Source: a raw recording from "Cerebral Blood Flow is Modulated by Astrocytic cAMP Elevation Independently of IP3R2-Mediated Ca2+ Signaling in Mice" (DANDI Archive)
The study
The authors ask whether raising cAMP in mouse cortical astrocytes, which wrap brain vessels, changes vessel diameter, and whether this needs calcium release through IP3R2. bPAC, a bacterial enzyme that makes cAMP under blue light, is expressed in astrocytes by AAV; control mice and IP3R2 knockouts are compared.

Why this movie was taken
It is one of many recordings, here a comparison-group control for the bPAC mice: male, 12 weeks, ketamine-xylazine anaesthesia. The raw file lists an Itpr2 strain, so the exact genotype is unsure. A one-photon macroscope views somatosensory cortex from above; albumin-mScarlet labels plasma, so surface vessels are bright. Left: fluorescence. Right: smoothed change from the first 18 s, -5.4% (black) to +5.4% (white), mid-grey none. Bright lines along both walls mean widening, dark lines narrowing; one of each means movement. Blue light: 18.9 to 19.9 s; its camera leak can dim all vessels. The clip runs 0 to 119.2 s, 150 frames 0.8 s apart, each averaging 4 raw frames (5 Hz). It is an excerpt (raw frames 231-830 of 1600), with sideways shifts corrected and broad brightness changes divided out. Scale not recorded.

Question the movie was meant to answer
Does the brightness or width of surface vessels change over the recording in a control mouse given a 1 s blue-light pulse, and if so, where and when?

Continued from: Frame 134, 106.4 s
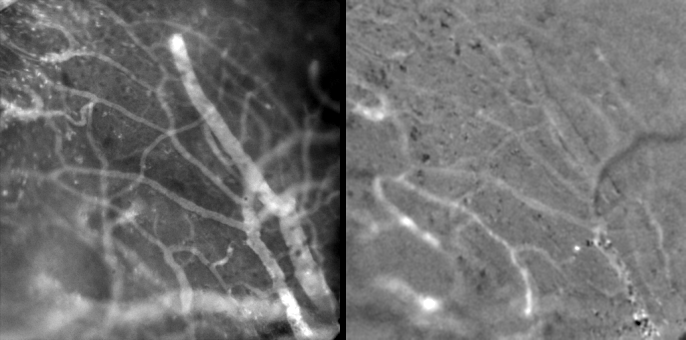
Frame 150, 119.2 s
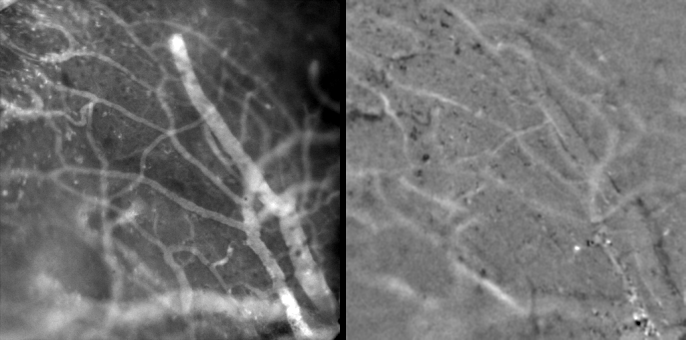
Plasma from the side branch now probably feeds the stem through the straight branch. Its slugs move down by 108.8 s, and at 109.6 s the plasma front meets the stem's lower part, which brightens from that entry toward the fork. The looping twig and the fork end of the link follow by 110.4 s, and the link is bright to its vein end by 112.0 s. The plasma seen in the link at 108.8 s is the preceding column moving off toward the vein. The stem is brighter above the straight branch's entry than below it, so this branch is probably its main plasma source here. Such joined, reversible paths fit an anastomosis between two venous territories better than my arteriole label, though vessel type remains unproven.

At 112.8 and 116.8 s, link and stem are bright while the upstream stretch and long vein carry low-plasma blood, as expected if the link is fed from the stem. By 119.2 s the stem is near its early average.

The segment's brightness beside the junction at 115.2 s was in its middle and far parts at 113.6 s, so it came from the twig's side. The trunk's unmatched edge lines fit slight movement or unmixed streams; its width is only about 1% above its early value. No paired wall lines appear 99 s after light, so these exchanges show no light-linked diameter response, though small changes could be hidden.

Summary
Surface vessels of somatosensory cortex carry blood whose plasma and red-cell content varies from place to place. Because albumin-mScarlet marks only plasma, passing slugs brighten or darken whole lumens. Before the light (0 to 18.9 s), the edge cluster, its limb and the long vein already exchange plasma-rich and red-cell-rich blood, often as unmixed parallel streams converging toward the trunk.

A thin link joins the long vein to a forked vessel, probably as an anastomosis, and its flow changes direction. It runs from the fork toward the vein until about 14 s, nearly stops by 16 to 20 s, carries the vein's plasma to the fork from about 23 s, slows to a creep after about 60 s, and runs from the fork to the vein again from 84 s to the end. The stem is mostly filled from the lower edge. Red-cell-rich blood dominates it from about 27 to 35 s and again from 48.8 s until it turns plasma-rich at 96.0 s; only around 36 to 46 s does plasma from the link push down it. Late plasma reaches the stem from the bottom-edge vessel (100.8 s) and the straight branch (109.6 s). The segment drains toward the junction throughout, fed by the looping twig. By 119.2 s most contrasts have weakened.

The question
Brightness changes throughout, mainly in the cluster, limb, long vein, link, stem and segment, but similar exchanges precede the pulse (0.0 to 10.4 s) and continue after it (24.0, 40.8, 63.2 s). No sustained paired wall lines show dilation or constriction. The trunk's width stays within about 1% of its early value, close to measurement noise, whereas large vessels in a bPAC recording of the same set widen by about 4 to 5% from 30 s, with both walls bright. The stem, even at its darkest (51.2 s), is no narrower than before the light. The movie answers largely: it argues against a large, network-wide width response to light in this control. It cannot exclude changes of a percent or so in the trunk, larger ones in thin vessels, or uniform brightness changes removed by processing. The faint late brightening of many branches (100 to 119.2 s) could be background bleaching, plasma redistribution or slight widening. One animal of unsure genotype cannot test the roles of cAMP or IP3R2.

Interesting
1. The link reverses twice (about 20 to 23 s and 84 s), and the stem is briefly pushed back (36.8 s), as their supplies compete. The first stall begins several seconds before the light and the second reversal comes 64 s after it, so light did not start the stall and is not needed for a reversal. Anastomoses may let small pressure differences reroute drainage. I am fairly confident of the directions; line scans or fast tracking of labelled red cells would test them.

2. Limb and upstream stretch often carry opposite contents, with an apparent period near 3.5 s, sometimes switching within 0.8 s. Unequal red-cell partition, breathing or vasomotion upstream could drive this. The alternation is clear, but its true rhythm and cause are uncertain because sampling may alias it. Imaging at 50 Hz or faster, with respiration and heartbeat recorded, would help.

3. The stem and bottom-edge vessel stay red-cell-rich for tens of seconds, then the stem recovers within 1.6 s at 96.0 s. Its unchanged outline argues against narrowing, leaving slow flow with red-cell aggregation or an upstream supply switch; which of these applies is uncertain. Two-colour two-photon imaging of plasma and red cells, with wall labelling, in awake and anaesthetized mice, would separate them.

